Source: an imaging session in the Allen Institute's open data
# A group of motor cortex neurons waits, then switches on with a burst in noradrenaline axons

A thirsty mouse waits seven seconds while a water spout creeps towards it. Averaged over trials, a group of neurons in its motor cortex seems to ramp up as the spout nears. On single trials there is no ramp. The cells stay quiet, then switch on together in less than half a second, at a moment that differs from trial to trial by several seconds. Noradrenaline axons running among them burst just as the switch begins and the animal appears to move, about two seconds before the tongue first touches the spout.

The session was meant to test something else: whether the mouse could move the spout with one chosen neuron. It collected every reward but showed no sign of improving. What the recording shows instead is how cortex and its noradrenaline supply pass from waiting to acting, and how that moment moves when the wait gets longer. All measurements come from one mouse on one day, in a 17-minute task.

## The circuit and the task

Layer 2/3 of motor cortex combines sensory and internal signals and passes them to the deeper layers that address the brainstem and spinal cord. Its noradrenaline comes from the locus coeruleus, a small brainstem nucleus whose axons branch widely through the brain. Other work has shown that these axons follow arousal and movement in a broadly coordinated way across the cortex (Collins and colleagues, eLife, 2023).

In this eight-month-old female, cortical neurons carried a red calcium indicator, and a virus aimed at the locus coeruleus put a green one into noradrenergic axons. A field half a millimetre wide, 197 µm deep in primary motor cortex, was imaged 19 times a second. It held 184 identified neurons, probably mostly excitatory. The axons were faint, so their signal is pooled from 97 small patches that they crossed. Activity is given as a percentage change in fluorescence. No video was available, so body movement is inferred from movement of the brain.

On each trial the spout withdrew and a sound cue played. The brightness of one control neuron then drove the spout forward in nine steps. If it arrived within ten seconds, a lick released water. The next trial followed about four seconds later, provided the neuron had briefly fallen quiet. After 25 trials the link from neuron to spout was weakened 3.8-fold for 56 trials, then restored for the last 35. The median wait went from 2.1 to 6.9 to 3.3 seconds. These are the first fast block, the slow block and the final fast block.

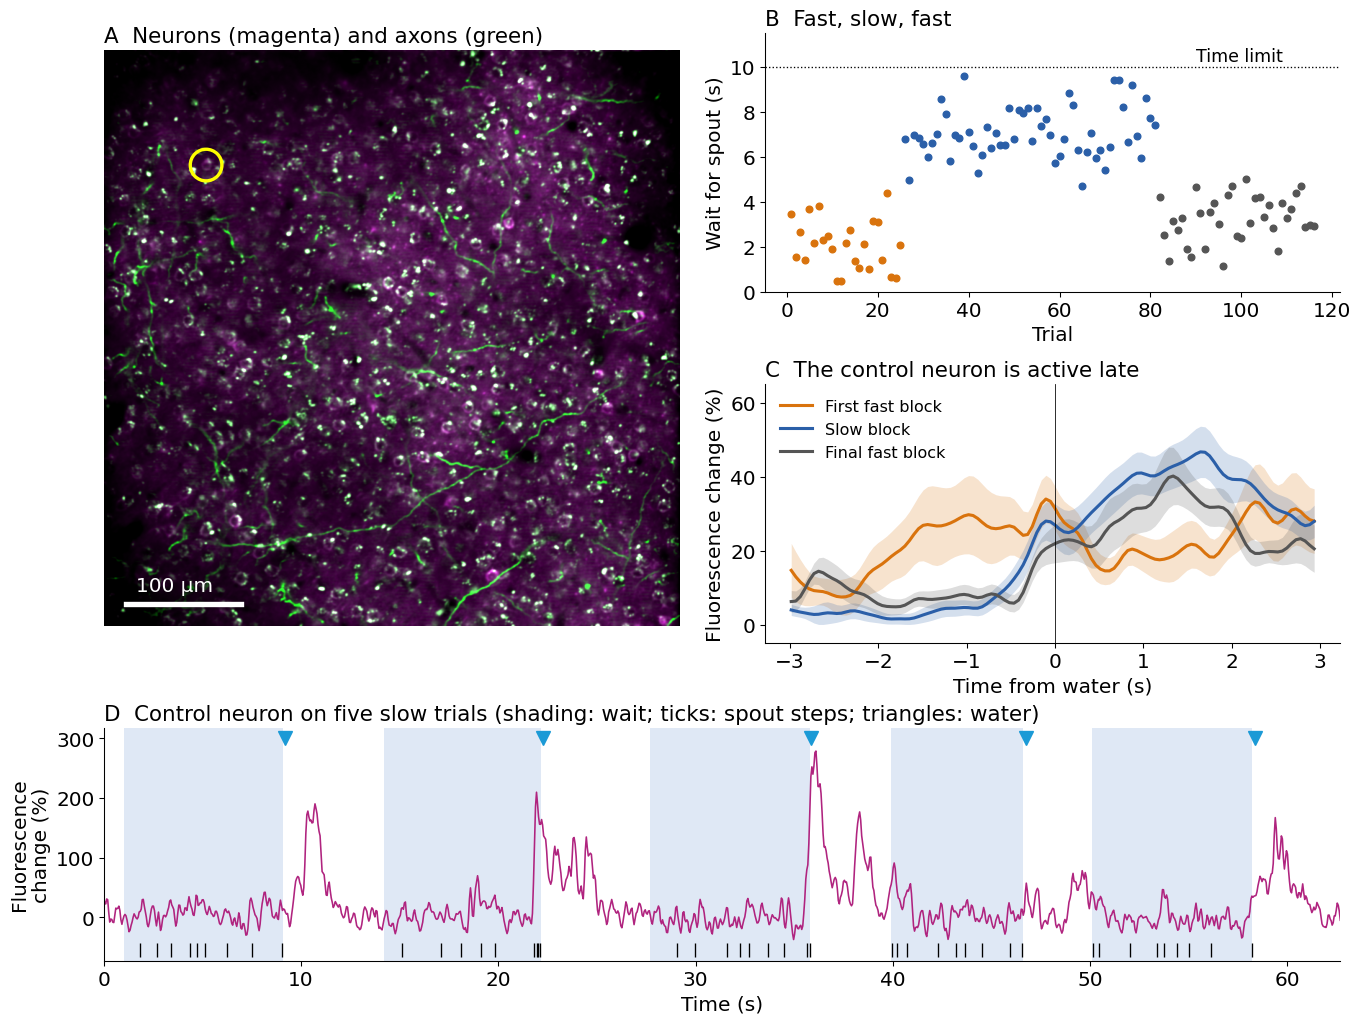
## 1. The control neuron was mostly active too late to matter

All 116 trials were rewarded, yet the control neuron (circled in panel A) did little of the work. Only 21 of its 138 large calcium transients peaked during the wait, although waiting filled 53% of the session. It was most active about 1.6 seconds after the spout arrived, while the mouse drank. Its average activity during the wait fell from 22% above baseline in the first block to 5% in the slow block and 7% in the final one.

The spout came anyway. The threshold for moving it lay so close to the cell's resting brightness that measurement noise, perhaps with undetected single spikes, crossed it in more than a third of quiet frames. About 70% of steps occurred while the cell showed no detectable activity. On 27 trials it was quiet for the whole wait.

The link did work. In the fast blocks, more activity meant a shorter wait (rank correlations −0.91 and −0.72). Even in the slow block the spout stepped at least twice as fast when the cell was active. But activity during the wait did not grow over that block, and the waits did not shorten: 6.8 seconds in its first quarter, 7.1 in its last.

Mice in this kind of task usually raise the chosen neuron's activity within tens of trials (Daie and colleagues, bioRxiv preprint, 2026). Here a quiet cell still earned water, so there was probably little pressure to change. On slow trials the mouse in effect faced a certain reward that approached at a pace it barely influenced.

## 2. An apparent ramp is an abrupt switch

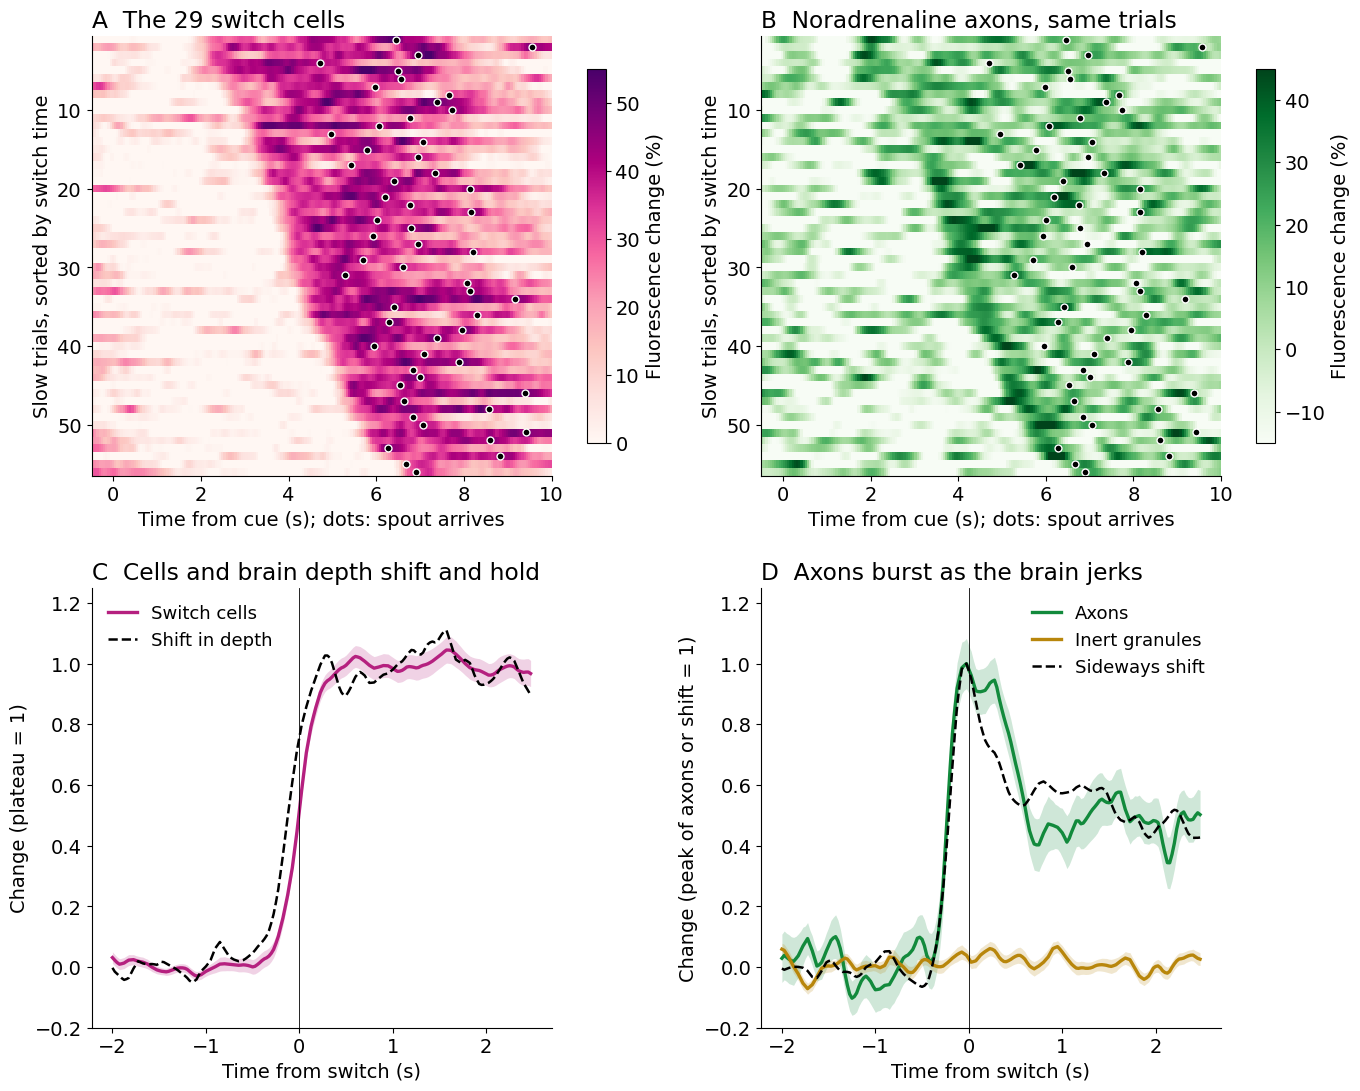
Twenty-nine neurons, 16% of those identified, reliably brightened over the slow wait. Call them switch cells. Averaged from the cue, they took 2.0 seconds to cover the middle 60% of their rise. Aligned to each trial's own onset, they took 0.4 seconds. They jumped by about 33% and stayed there until the water came, then lost about half of the rise within a second.

The jump was a shared event. Two separate halves of the group placed it within half a second of each other on 51 of 56 trials. The 0.4-second rise was measured in one half using onsets taken from the other, so it does not come from lining up noise.

The switch came a median of 4.0 seconds after the cue, with a range of 2.1 to 6.6 seconds. It preceded the first tongue contact by a median of 1.9 seconds, though licks that missed the spout went unrecorded. It followed neither a fixed clock nor a fixed spout position. On slow trials it typically came after the fifth step. In the final fast block it came sooner, at 2.4 seconds, but further along, after the sixth or seventh. Individual steps did not obviously trigger it: 48% of switches fell within 0.4 seconds after a step, against 45% expected by chance.

The body probably switched too. The brain jerked sideways by about 0.7 µm, then shifted slightly in depth and stayed shifted, as shown by inert fluorescent granules moving into and out of focus. The depth shift matched the neural onset within half a second on 50 of 56 trials. The likeliest cause is a change of posture, such as bracing, opening the jaw or reaching with the tongue.

Such a shift can mimic activity. Granules changed by between −19% and +25% over the wait, about as often down as up, and 13% of them would have passed as switch cells. Fifteen switch cells rose more than any granule, the largest by 90%. The other 14 lie within the range that movement can produce, so the true group may be half the size.

Frontal cortex is known for ramping activity that anticipates timed movements (for example, Yang and colleagues, Nature, 2025). These cells look more like part of the action than like its timer. A gradual build-up may happen elsewhere, with this group recruited once it passes a threshold. That is a guess, and the cells could equally be reporting sensation from the new posture.

## 3. Noradrenaline axons burst as the movement begins

The axons were at their dimmest during the still, early part of a slow wait. At the switch they brightened by 40 to 50%, depending on the patches pooled, with a rise on 51 of 56 trials. Within a second they had fallen halfway back, while the cortical cells remained on (panels C and D above). The burst was nearly as large on the 36 trials in which tongue contact was still more than 1.5 seconds away. It also accompanied the switch in the final fast block, at 35%.

The axons reached half their rise 0.21 seconds before the neurons (95% interval 0.18 to 0.26). Some or all of that lead may reflect the faster green indicator. They led the shift in depth by 0.12 seconds, but rose together with the sideways jerk, to within 0.05 seconds. The burst therefore accompanied the movement, with no sign of preceding it.

Thin axons are vulnerable to movement, but the burst is unlikely to be an optical effect. It was positive in 86 of 97 axon patches, whereas granules split about evenly and together changed by 2%. Nor did the axon signal follow the brain's fastest vibrations, as an artefact should. Discounting what the brain's position could predict left about 60% of the burst but little of the later plateau. Discounting its speed as well left half or less. The axons also brightened by about 10% at jerks outside the switch, so the burst is probably a strong case of a general movement signal.

Water brought no comparable burst. The axon signal fell by 9 ± 2% (mean and standard error) across its delivery. Nor did the first unexpectedly slow trial raise the average signal. Locus coeruleus axons can report prediction errors (Jordan and Keller, eLife, 2023), but water here was never in doubt, and one surprising trial is a weak test.

The pattern resembles that of monkey locus coeruleus neurons, which fire briefly when an action is initiated (Bornert and Bouret, PLoS Biology, 2021). A common command may reach the nucleus, the muscles and the cortex at about the same time. Noradrenaline acts through relatively slow receptors, so it seems better placed to support the new state than to trigger it. Calcium in axons is also only an indirect measure of release.

## 4. The reaction to the cue faded around the time the spout slowed

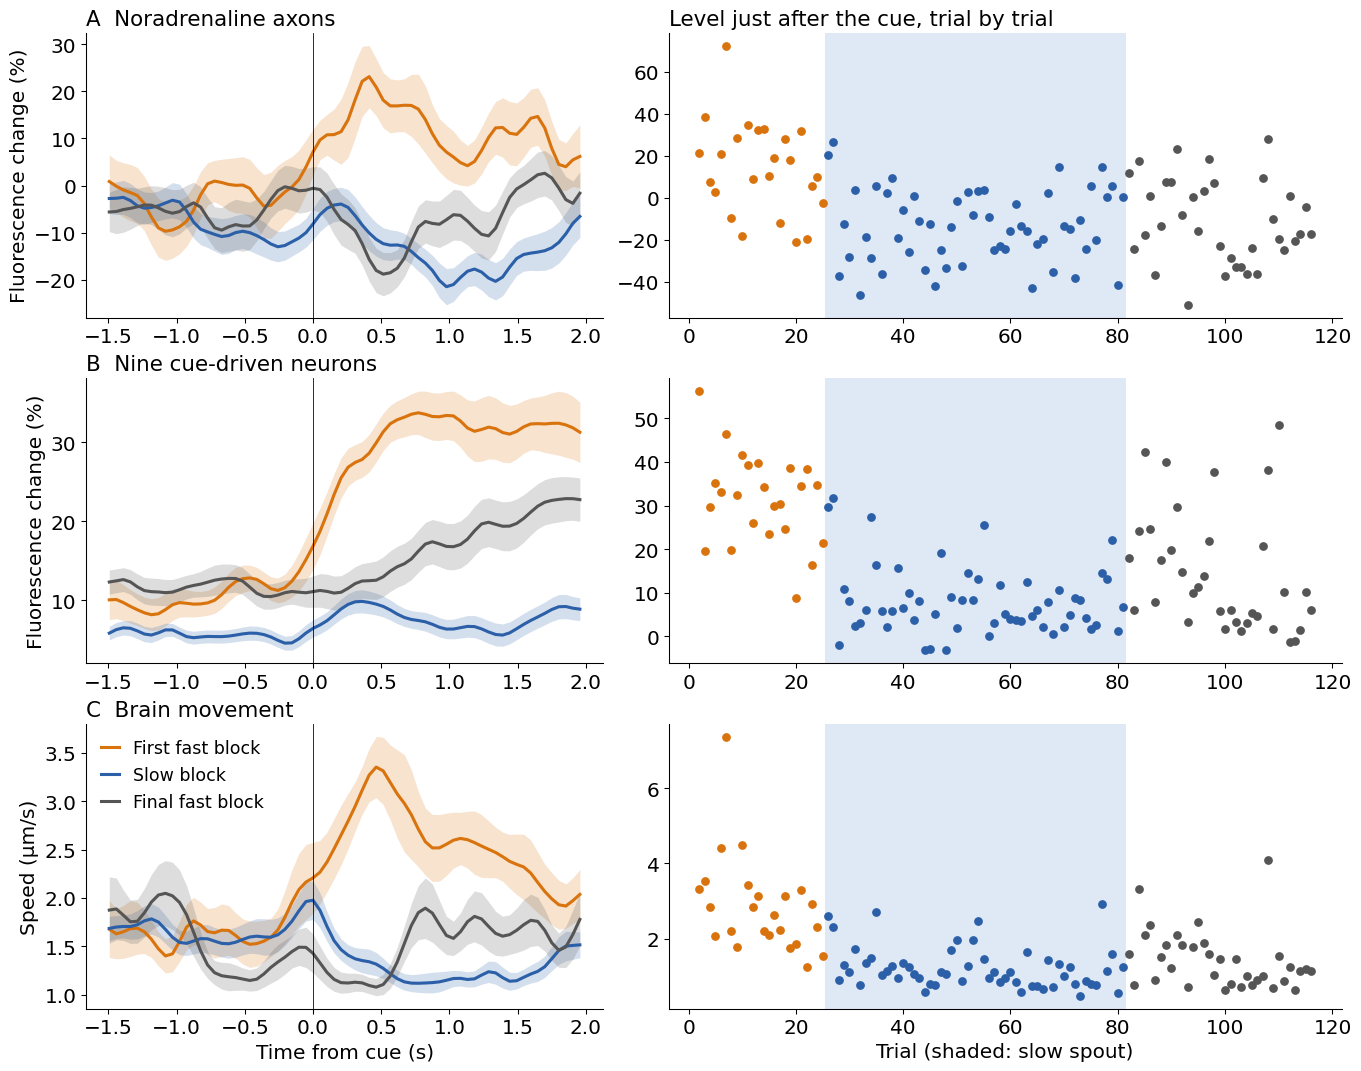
In the first block, with water about two seconds away, the start of a trial was itself a call to act. The axons brightened by 18 ± 6% in the second after the cue. Nine neurons, four of them switch cells, rose by 21%, and the brain's movement nearly doubled. The reaction began slightly before the sound, so the withdrawing spout probably contributed.

The neurons' reaction persisted on the first two slow trials and then dropped. The axons and the movement declined too, but their drop could have come several trials before or after the slowing. Across the slow block the axons changed by −5 ± 3% after the cue and the nine neurons by about 3%. Choosing cells for their response inflates the early figure, but on independent trials the fall was still from 13% to about 1%. The cells had not faded from view: they remained about as active at the spout's arrival in all three blocks (35%, 30% and 33%).

Restoring the link did not restore the reaction, though the spout never regained its early pace. Neurons and movement recovered partly for about ten trials, but over the final block the axons still changed by −5 ± 5% and the neurons by 3%. Among trials with a similar early advance of the spout, the axons stood 7% above their session average in the first block and 17% below it in the last.

Trial by trial, the axon signal after the cue closely followed how much the brain moved (rank correlation 0.72). The axons therefore seem to report whether the animal acts on the cue more than the cue itself.

One reading is that a few long waits taught the mouse that acting at once was pointless, and it postponed its effort. If so, the main adaptation to a harder task was patience. Against this, movement at the cue was already declining during the first block, and a smooth decline describes it as well as a sudden drop. Habituation or waning thirst could also explain why the reaction never fully returned. One sequence of blocks cannot separate these accounts.

## 5. The axons share a signal, but neurons follow it unequally

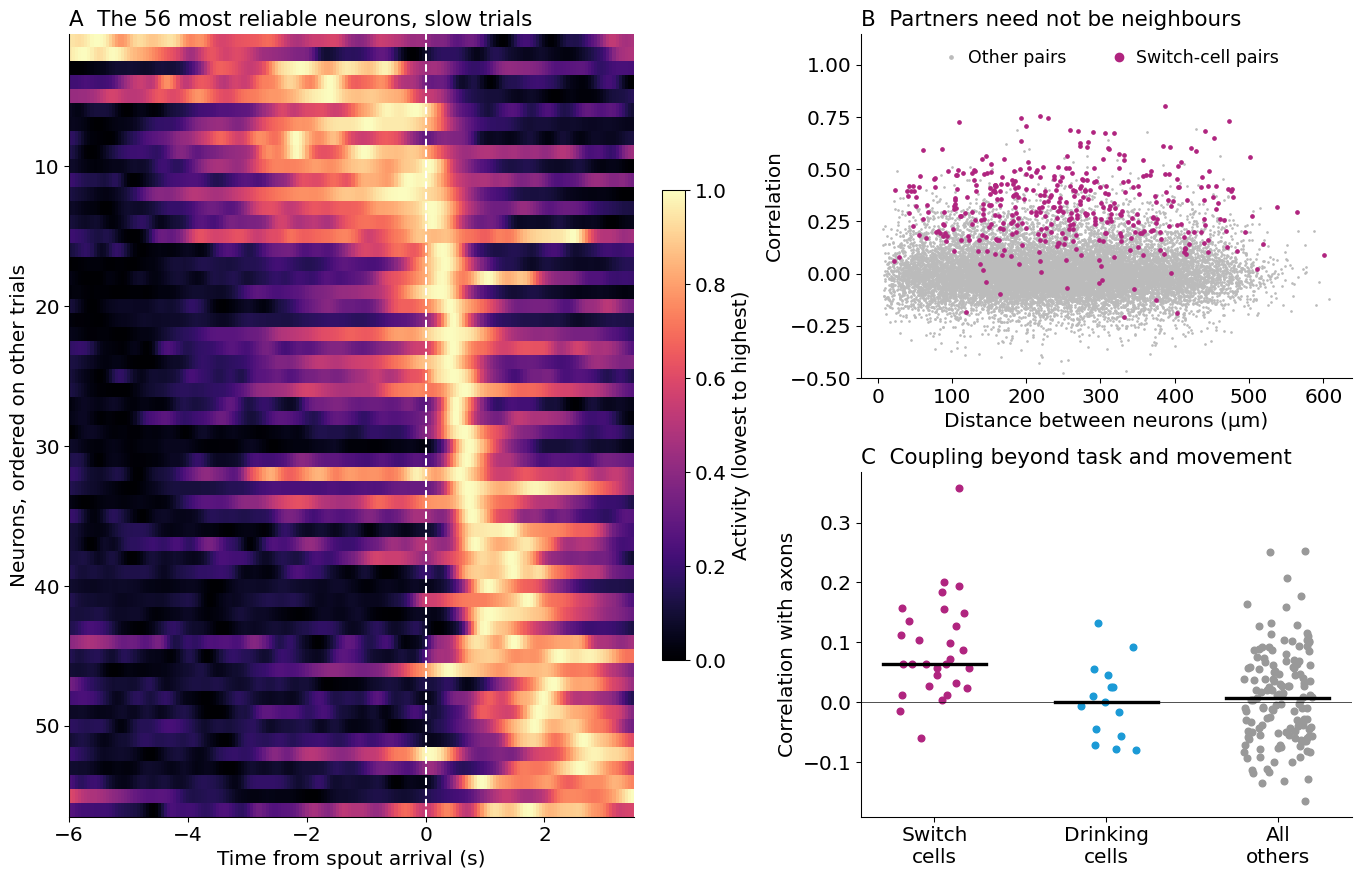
Axons in the two halves of the field, centred 260 µm apart, fluctuated together with a correlation of 0.60. Two intermingled sets of axon patches agreed no better (0.61), and axon-free tissue gave 0.01. The agreement remained at 0.4 to 0.5 after allowing for task events and brain movement. At this scale the noradrenergic input carries a common signal, though pooling would hide differences between single fibres. Some fibres may be branches of the same few neurons, so this need not hold for the whole nucleus.

Cortical cells differed in how they tracked it. Beyond task events and movement, 48 of the 184 neurons rose with the axons and 29 fell, or 44 and 20 with a stricter allowance for movement. About one of each would be expected by chance. The correlations were modest, ranging from −0.17 to 0.36, and changed little after allowing for the glow of surrounding tissue.

The coupling was related to a cell's role (panel C). Sixteen of the 29 switch cells followed the axons positively and none negatively. Among 15 drinking cells, which peaked more than a second after the spout arrived, only two were positive.

Lying near a visible axon made no difference (rank correlation with distance 0.05). This fits a signal that spreads diffusely, although axons above and below the plane were unseen. More simply, the switch cells and the locus coeruleus may share inputs related to small movements that went unmeasured.

## 6. Cells with the same job are scattered

Task events predicted some of the activity of 124 neurons on held-out trials. That count is generous, because trial-locked brain movement also made 41% of the granules weakly predictable. About a third of the neurons were more predictable than 95% of granules.

The 56 most reliable formed a sequence concentrated around the reward (panel A). Ten peaked earlier in the wait, 29 between half a second before and one second after the spout's arrival, and 17 later. Many switch cells thus added a further peak, at the moment of licking, to their plateau.

The sequence had no detectable map. Switch cells were as widely spaced as randomly chosen neurons. Pairs of them correlated at about 0.32 when less than 100 µm apart and 0.31 when more than 300 µm apart (panel B). The average for all pairs was near 0.01 at both short and long range. The most similar pair in the field, at 0.80, lay 386 µm apart, far too distant to be one cell seen twice.

The group could act together before the task's first reward. Sixty sites were monitored for 104 seconds beforehand, and their pattern of pairwise correlations resembled that in the task (0.59). This was not true rest, because five unrewarded trials were started during it. In the 20 seconds before the first cue, the monitored switch cells were quiet and the resemblance was absent (0.03, against 0.25 to 0.44 in equally long stretches afterwards). Shared input during movement or expectation could therefore bind the group, without any special connections among its cells.

## 7. A few cells stand out, and some ignore the task

One bright switch cell was almost a gauge of the animal's state. It nearly doubled in brightness on switching, followed the brain's shift with a correlation of 0.76, and was the neuron most tightly coupled to the axons. A change of focus predicted only about a seventh of its rise. It may encode a held posture.

Another cell kept the opposite schedule. It was active between trials, peaked 0.4 seconds after the cue at about four times its level around reward, and subsided during the wait. It could mark the end of drinking or the spout's withdrawal.

A third was active around nearly every cue early in the session, averaging 56% above baseline. Later it joined in only occasionally, averaging 17% in the slow block and 13% in the final one. Its decline began about three trials before the spout slowed, a further reason not to credit the slowing with every change.

Thirty-four neurons, 18%, showed no relation to the task in either their overall activity or the timing of their transients. They were sparsely active, with a median of about 15 transients against about 90 in the most reliable cells. Still, 26 of them produced at least ten. They may serve movements that this task never called for, or fire too rarely to reveal a preference. Wholly silent neurons would have gone uncounted.

## What this session adds

In this mouse, the noradrenaline axons and a scattered group of motor cortical neurons marked the same event, apparently the passage from stillness to action. The axons marked its onset with a burst, and the neurons stayed on until the water came. Early in the session the cue set off such a reaction. When the spout slowed, activation came instead at a variable point in the wait, and trial averages blurred it into a ramp. Whether the burst helps the cortex hold its new state is untested. Silencing these axons during the wait, while filming the face and limbs, would address it.

